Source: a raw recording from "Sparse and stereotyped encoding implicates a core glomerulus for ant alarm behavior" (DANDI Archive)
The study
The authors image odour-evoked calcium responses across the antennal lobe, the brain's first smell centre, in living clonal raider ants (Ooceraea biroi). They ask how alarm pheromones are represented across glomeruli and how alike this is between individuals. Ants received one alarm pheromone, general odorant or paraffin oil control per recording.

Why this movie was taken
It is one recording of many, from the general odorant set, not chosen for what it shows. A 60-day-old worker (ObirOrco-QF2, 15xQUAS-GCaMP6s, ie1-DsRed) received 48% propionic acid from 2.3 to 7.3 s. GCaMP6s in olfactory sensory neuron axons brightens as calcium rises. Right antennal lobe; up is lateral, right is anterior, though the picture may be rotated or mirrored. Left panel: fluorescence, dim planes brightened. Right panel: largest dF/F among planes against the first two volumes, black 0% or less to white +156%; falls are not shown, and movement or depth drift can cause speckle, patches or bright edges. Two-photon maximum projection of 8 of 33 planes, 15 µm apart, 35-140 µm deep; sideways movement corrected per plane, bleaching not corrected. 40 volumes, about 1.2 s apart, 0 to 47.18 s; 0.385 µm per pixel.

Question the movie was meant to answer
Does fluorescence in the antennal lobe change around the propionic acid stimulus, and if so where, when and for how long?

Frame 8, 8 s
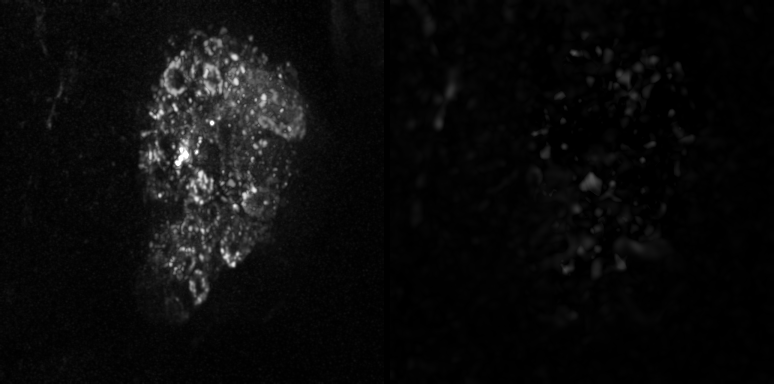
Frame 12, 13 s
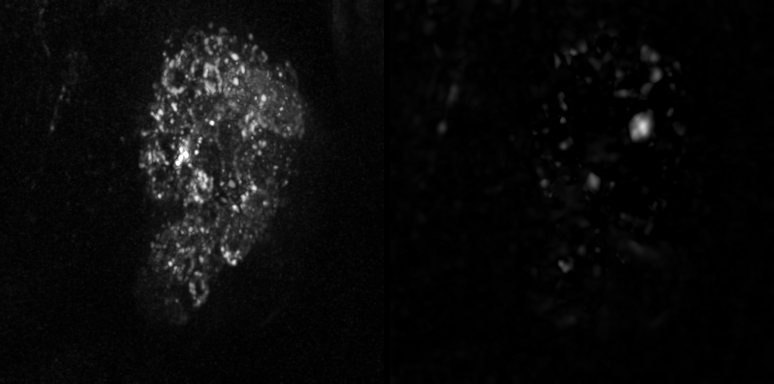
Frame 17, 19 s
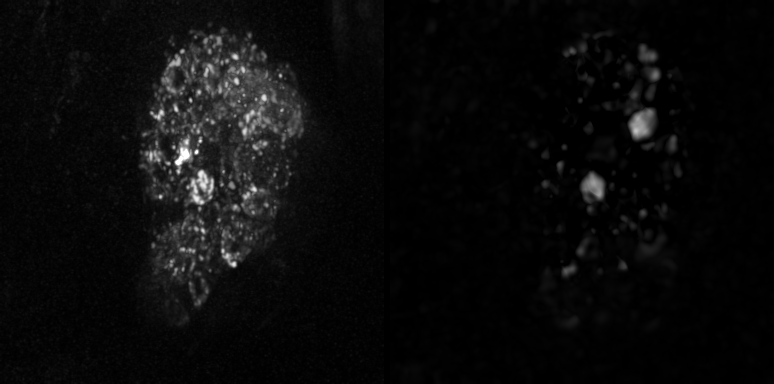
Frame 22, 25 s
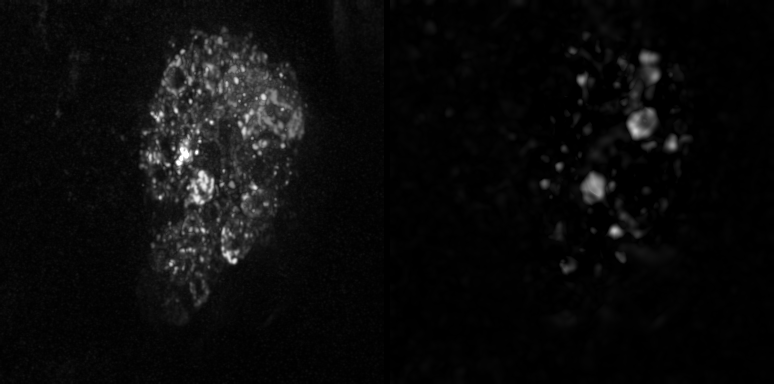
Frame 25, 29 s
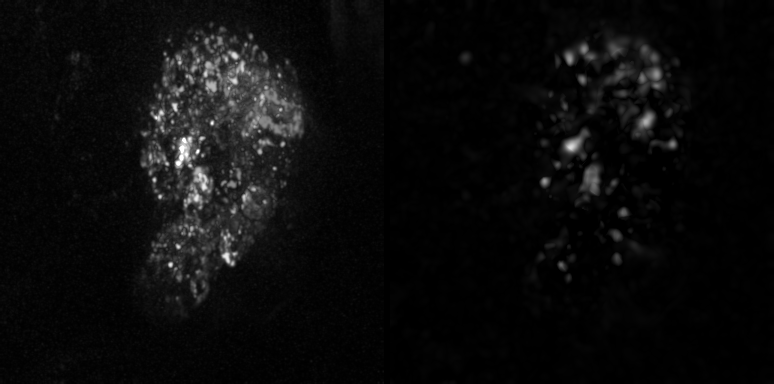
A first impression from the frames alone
One glomerulus brightens only after nominal odour offset and stays high for well over 10 s. Seen: dF/F here is near zero at 8 s, about 14% at 10 s, 59% at 11 s and 88% at 13 s. It peaks near 98% at 16 s and is still clear at 28 s. The onset fills a compact glomerular shape while surrounding outlines barely change. Known: GCaMP6s should clear within seconds once firing stops, and fly sensory axons can show off and prolonged responses. Inference: lingering acid, slow odour build-up, an off-response, or persistent firing or calcium. Two other ants given propionic acid showed a similar slow rise in a similar place, which argues against chance. Odour specificity is unproven in this recording.

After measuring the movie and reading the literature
A smell signal starts late and lasts long
In a live ant given a five-second puff of propionic acid, one cluster of smell-nerve endings brightened about two seconds after the puff should have ended and stayed bright for some 18 seconds; a similar late signal appeared in two other ants but not clearly in this ant's repeat, and its cause is untested.

The tests that would settle the cause could not be run: two pulse lengths, a measured odour trace, a paraffin oil recording and registration of all 33 planes. The same-ant repeat also failed to show this glomerulus clearly, though motion makes that inconclusive.

What is seen. Smell-nerve endings in one compact glomerulus stay flat through the nominal pulse, then brighten: 0% at 8.5 s, 15% at 9.7 s, 67% at 10.9 s, about 100% by 14-16 s, and at least 70% until about 28 s. Plain fluorescence shows the same step, above all 1,722 control disks. Tissue structure does not jump at onset and sideways slip cannot produce the brightness. The movie projects 8 of 33 planes, so slow depth drift remains possible; local structure does drift, and after 29 s motion spoils the trace.

Does it recur? The strongest sustained late riser lies in a similar part of the lobe in 3 of 3 ants given propionic acid, and in 3 of 4 movies. Two positions match closely; the third is looser, in a movie with motion and many such spots. Isopropanol in this ant gave none, and 4-methyl-3-heptanol in another ant gave a late riser elsewhere. With one movie each, odour specificity is not established.

What it may mean. All three onsets fall near nominal offset. One appears to begin at 6.0-7.3 s in dF/F, but plain fluorescence rises only at 8.5-9.7 s and that movie jumps at 4.8 s. An off-response is therefore not excluded (about 20%). A lagging response, from slow odour arrival and clearance or slow axonal calcium, is more likely (about 60%, inferred): the laboratory's related methods expect peaks in volumes 9-14, after the nominal pulse, and the steadier ant keeps rising until 18 s. Against it, isopropanol and some 4-methyl-3-heptanol regions change by 3.6 s.

A companion signal. The large neighbour dims by up to 37% and recovers in both propionic acid trials of this ant, less in isopropanol. Inhibition, acid quenching and depth movement are all untested.

Known already? The nearest opened paper finds off and prolonged calcium responses in fly receptor axons, with propanoic acid causing negative then off responses in some glomeruli. Five-second odours evoke a delayed, slowly rising component in fly axons, and locust receptor neurons have delayed and offset firing. The dataset's own paper could not be opened. What is left as new is an ant case at a similar position in three animals: modest interest.

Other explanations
1) True OFF response (rebound after inhibition), about 20%. For: 3 of 3 onsets near nominal offset; neighbour dims; fly acid responses can be negative then off. Against: G1 falls little beforehand (-3 to -11% in f3-8, baseline SD 10%); dF/F in 1209 rises by 6.0-7.3 s; 4806 keeps rising for about 10 s after offset. Needs two pulse lengths; not available.

2) Depth drift or a sampled-plane effect, about 12%. For: 8 of 33 planes; neighbour dims as G1 brightens; slow local drift (0.96 to 0.85); no G1 in the repeat; 1209 jumps at f5. Against: structure stable over f9-12; dimming recovers by about 28 s while G1 is still +42 to +71%; 8964 dims without a clear G1 rise; compact rise in 4806, structure correlation 0.88 or above.

3) Spontaneous event, about 5%. Against: similar place and time in 3 of 3 ants. Needs a blank movie; not available.

4) Acid/pH effect on the indicator, about 3%: acid lowers GCaMP brightness (established knowledge), so it fits the dimming better than the rise.

5) Persistent firing after odour clearance: not separable from lingering odour, included in the first explanation.

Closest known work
PMC5960692 (opened): nearest. Fly receptor-neuron axons (Orco driver, GCaMP), 10 s odours including propanoic acid, photoionisation-checked pulses; on, off and prolonged classes (medians 25, 44, 27%); acetic and propanoic acids give negative responses sometimes followed by off responses. Same: odour, cell type, compartment, post-stimulus signal. Differs: fly, checked pulse shape. Left as new: only the ant case and its similar lobe position in 3 ants.

PMC3226658 (opened): fly receptor axons, 5 s odours, delayed slowly rising store-dependent component, durations about 40-90 s. Same: pulse length, compartment, slow course. Differs: bioluminescent sensor, other odours.

PMC9925048 (opened): locust receptor neurons with excitatory, delayed, offset and inhibitory motifs. Differs: spikes, 1 and 4 s pulses, other insect.

PMC11265976 (opened): same ant line and preparation, includes propionic acid; timing not discussed in passages read.

PMC6581506 (abstract only): fly receptor-axon calcium sustained on long time scales.

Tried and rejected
Focus jump at onset: not seen over f9-12. Sideways slip: cannot reach the brightness. Saturation: none before f26. Bleaching as cause of the neighbour's dimming: it recovers. 'Onset inside the pulse in 1209 rules out an off-response': withdrawn as decisive after a check, since panels disagree and the movie jumps at f5. G1 in the same-ant repeat: brightness 224-523 units, no sustained step, inconclusive. Searches for the source paper and for odour adsorption gave no usable test.

